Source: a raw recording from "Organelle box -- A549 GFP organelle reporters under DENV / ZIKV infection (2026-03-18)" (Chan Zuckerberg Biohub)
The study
Live A549 human lung adenocarcinoma cells, each well carrying one GFP-tagged organelle marker, were imaged in 3D every 6 h on a spinning-disk confocal, either uninfected or after dengue or Zika virus was added. With this marker there are 8 dengue fields (well C3), 8 Zika fields (D3) and 5 uninfected fields (B3).

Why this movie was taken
It is one field of dengue well C3, part of a systematic collection for comparing organelles across conditions; nobody chose it for what it shows. Left: GFP-tagged VPS35, a marker for retromer / endosomes, as the archive's maximum projection, which may not span the whole cell depth; gamma 0.7, brightest parts can saturate. Right: label-free phase, one plane. Scale 0.353 µm per pixel. Only 4 frames, at 0, 6, 12 and 18 h after the first; filming began a few hours after virus was added, dose not given. No channel reports which cells are infected. Cells can move, divide or detach unseen between frames. Bleaching, drift and focus are uncorrected. Fields of one well may overlap and are not independent replicates.

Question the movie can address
Over 18 h in a dengue-exposed well, what happens, if anything, to the VPS35 signal and to the cells' shape, number and arrangement?

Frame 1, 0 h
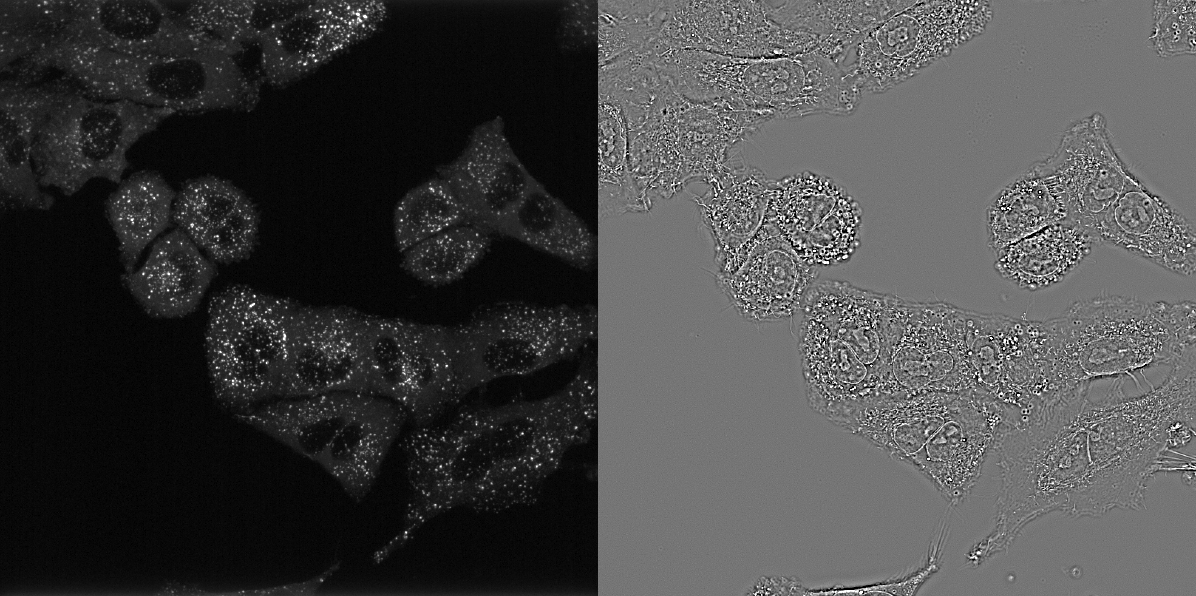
These A549 lung epithelial cells recycle membrane proteins through endosomes, and VPS35 is the core subunit of the retromer that does the sorting. Retromer is recruited from the cytosol by Rab7 and sorting nexins, and it helps send cargo from endosomes back to the Golgi or plasma membrane. The tagged protein accordingly shows two pools: bright puncta, most likely retromer-coated endosomes, and a dimmer diffuse cytosolic haze that is largely excluded from nuclei. Puncta lying across some nuclei probably sit above or below them, since the image is a projection.

Dengue virus is known to enter by endocytosis, fuse from acidified endosomes and then replicate on remodelled ER. The experiment therefore asks whether this endosomal system, or the cells themselves, change as infection could proceed. Nothing here identifies infected cells.

A few hours after virus addition, the cells are attached in islands with open space between them, mostly spread flat with intact nuclei. Endosomes are scattered through the cytoplasm, and in one cell of a compact trio they gather beside the nucleus. Cells differ in how bright and numerous their puncta are. One member of that trio is rounded and coarsely granular in phase; it could be thicker, weakly spread or stressed, and one frame cannot separate these.

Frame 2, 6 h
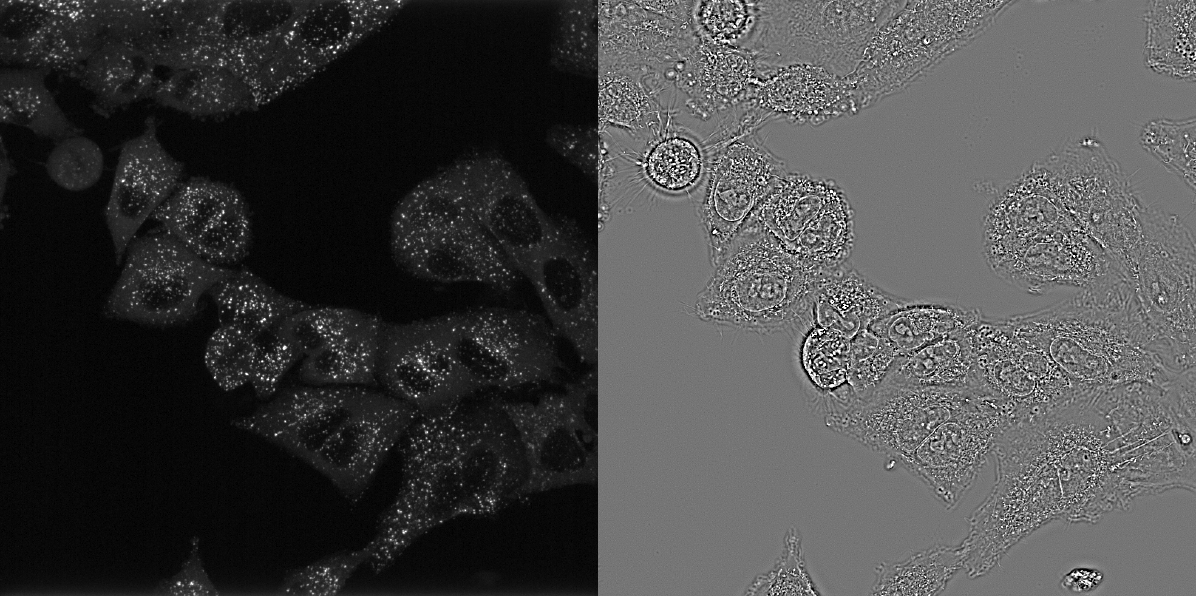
The A549 cells keep spreading, rearranging and probably dividing, while their retromer system stays largely as it was: most cells still carry many VPS35 puncta over a dim cytosolic pool. In the compact trio, one cell has become a tapered spindle, and another has flattened, with endosomes around its nucleus. The coarsely granular third cell is hardly changed: it keeps its compact outline and rich puncta, and two nuclei are now clear in it. The rounded pair across the gap has spread but still lies roughly 10 µm from the central island; only its elongated neighbour reaches the island's end. In the island, two adjacent cells lie where one cell with a single nucleus was, which fits a division between frames.

The upper sheet has drawn back from the trio, and in the opening a cell has rounded up on thin retraction fibres, with mostly diffuse VPS35 and few faint puncta. It is about 18 µm across and shows no nuclear shadow, which favours mitotic rounding with the nuclear envelope broken down, although a tall cell's cytoplasm could hide a nucleus in projection. Early detachment remains possible. Retromer may have left its endosomes, or the projection may miss part of this taller cell. Other cells have rounded at the upper edge and in the island, where one keeps bright puncta, so rounding does not always go with puncta loss. None of this is specific to dengue.

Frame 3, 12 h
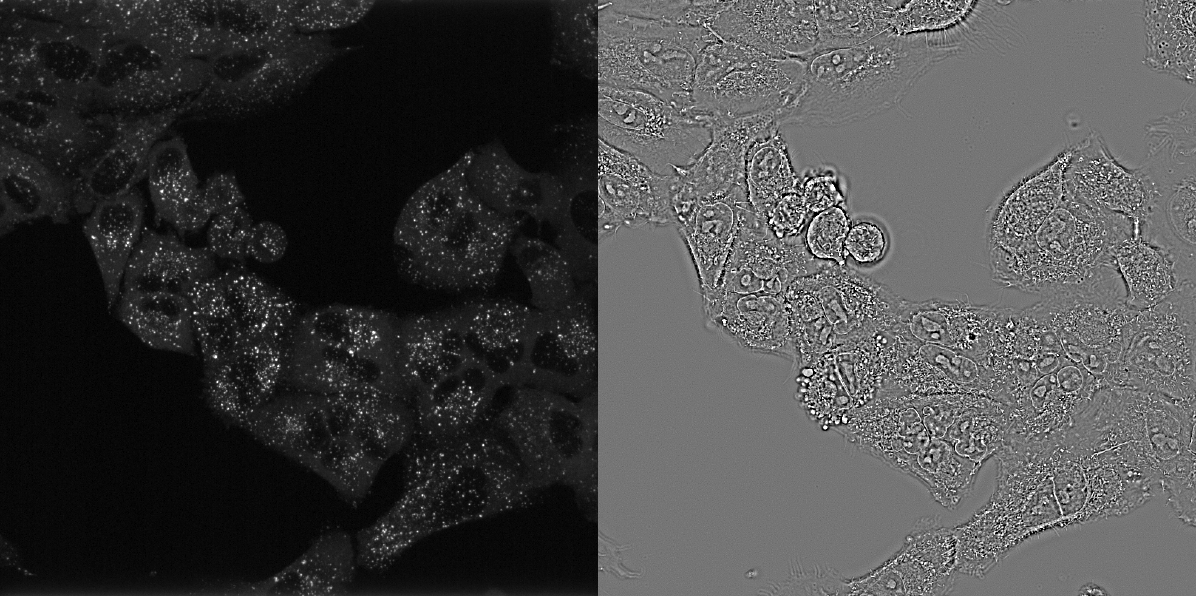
The A549 cells reorganise and their nuclei multiply over this interval, while retromer still sits on endosomes: VPS35 puncta persist over a cytosolic haze. In the lower island, four nuclei lie close together where there were two, and the adjoining part of the island has gained nuclei as well. Mitosis between frames explains this best. No clear cell boundary separates the four in the VPS35 signal, so they could belong to tightly packed daughters or to a multinucleate cell. The upper sheet has spread again to meet the former trio, closing the gap that had opened. Its puncta are dimmer than the central island's, as they were at the start; thinner cells or less endosomal retromer could explain that difference between neighbours, but whole-field bleaching could not.

The rounded cell with mostly diffuse VPS35 is gone from its place, and spread cells with puncta lie around that area. Mitosis followed by respreading would fit, but I cannot trace its fate. Beside them, about four small, rounded, punctate cells or cell bodies have appeared where the bright round trio member, with its two nuclei, sat. They could be recent daughters, contracted neighbours or fragments of a dying cell.

The island's outer cell has spread from its rounded state, yet bears bleb-like bodies at its margin, possibly stress. Across the gap, the cells flanking the pair have contracted and partly separated, while the pair stays spread. None of this identifies infection.

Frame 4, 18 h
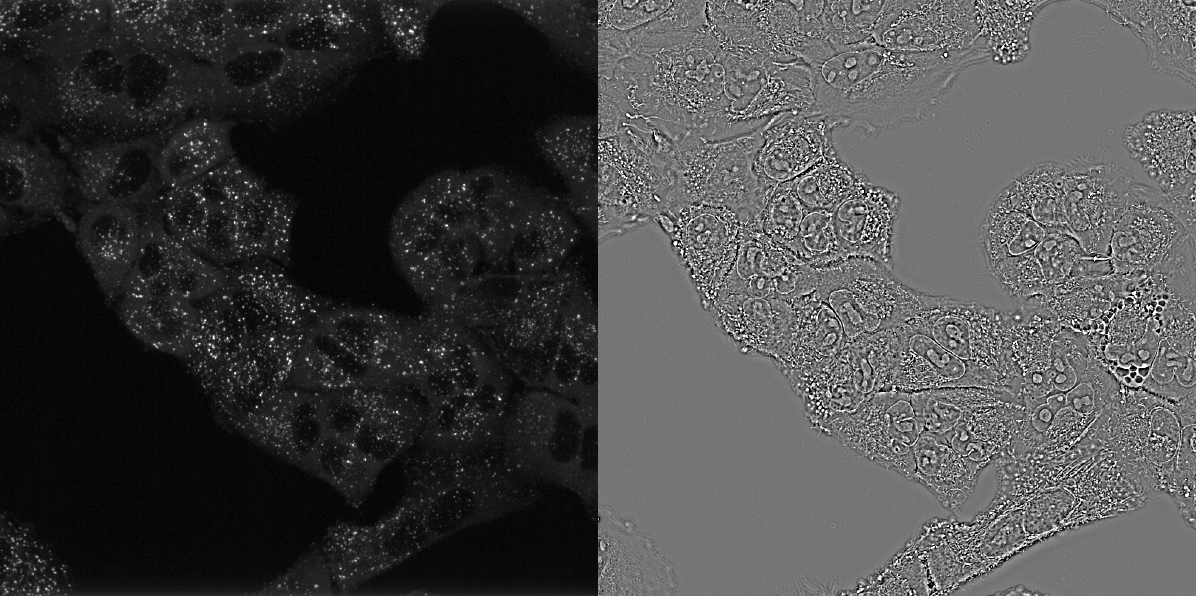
The A549 cells consolidate, and retromer remains on endosomes. Where the small rounded bodies sat, four nuclei now lie in flat, joined cytoplasm full of VPS35 puncta. That argues against my suggestion of dying fragments and fits recent daughters respreading, because only two nuclei were visible in the cell that occupied this place before it rounded. No division was caught, and no clear boundary separates the four, so a multinucleate cell remains possible. The lower island keeps its own group of four nuclei. The island's outer cell has lost most of its marginal blebs, so that state was probably transient. Across the gap, the separated cells have closed into a rounded group that meets the island.

One cell below that group now holds many round, closely packed, vacuole-like bodies, mostly about 2 µm across. In phase they are dark while dense structures such as nucleoli are bright, which suggests watery vacuoles more than lipid droplets, although focus can reverse this contrast. VPS35 does not outline them, and its signal is low inside the clearest ones, so swollen endosomes are unproven; macropinosomes, vacuoles from swollen ER or early degeneration are alternatives. A virus effect is possible, but a single cell without an infection marker cannot show it.

Over 18 h, the cells grow from covering nearly half of this field to more than 60%, with denser packing and without widespread cell loss or obvious collapse of endosomal retromer. Uninfected fields would be needed to judge subtler changes.

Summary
Retromer cycles between cytosol and endosomes, where its core subunit VPS35 helps send cargo back to the Golgi or plasma membrane. In these A549 cells the tagged protein forms puncta, probably retromer-coated endosomes, over a dim cytosolic pool largely excluded from nuclei. Both pools are present in all four frames.

The cells changed more than their endosomes did. At 0 h they formed islands, some compact. By 6 h several had spread, while others had rounded, including one on retraction fibres with mostly diffuse VPS35 where the upper sheet had drawn back from the trio. By 12 h that gap had closed, nuclei in the lower island had gone from two to four, and about four small rounded bodies replaced a compact cell with two nuclei. By 18 h four nuclei in flat, punctate cytoplasm occupied that place, the islands were joined, and one nearby cell was full of vacuole-like bodies. Division, migration and respreading together probably explain the denser packing, but the 6 h gaps hide the individual events.

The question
Partly answered. From 0 to 18 h the cells went from covering about 47% to 63% of the field. VPS35 stays punctate in most cells: puncta that stand out from the haze remain at about 65 per 1000 µm² of cell area, without general collapse around nuclei. Both pools dim slightly, the haze by about a fifth and typical puncta by about a tenth. Two other dengue fields, one overlapping this one, dim similarly, whereas three uninfected fields hardly do. With one well per condition, unequal crowding, no usable 6 h frame in those controls and no bleaching correction, this is a lead and not a dengue effect.

Rounding, respreading and denser packing also occur in the uninfected fields, which fill even further, to 75–84%. These behaviours therefore need no virus. Whether dengue slows the filling cannot be judged from one well and different starting densities. Infected cells are unmarked, so the movie cannot say whether dengue caused or prevented anything.

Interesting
1. The rounded cell at 6 h has mostly diffuse VPS35 and no nuclear shadow, while another rounded cell keeps bright puncta. Rounded uninfected cells show both patterns too, so virus is not required. Retromer may leave endosomes in mitosis, or the projection may miss puncta in tall cells. Low confidence in the cause. Test with a DNA marker, full-depth stacks and imaging every few minutes.

2. One cell at 18 h is packed with round, phase-dark bodies about 2 µm across, not outlined by VPS35. Two cells in another dengue field of the same well hold smaller dark bodies at 18 h; I saw no similar cell in three uninfected fields at that time. Macropinosomes, swollen endosomes, degeneration or swollen ER are possible; Zika, a related virus, is reported to cause ER-derived vacuoles [PMC6971992]. I am confident of the change in phase, not of its identity or any viral link. Test with ER and LAMP1 markers, dextran and lipid dyes plus dengue antigen staining, with blind counts in both conditions.

3. Nuclei double in place: two become four in the lower island between 6 and 12 h, and two become four at the site of the small rounded bodies by 18 h. Daughters may stay packed together, or cytokinesis may fail and leave multinucleate cells. I am fairly confident of the counts, less of the cause; no boundary is clear in the VPS35 signal. Test with membrane and histone markers and frequent imaging in both conditions.

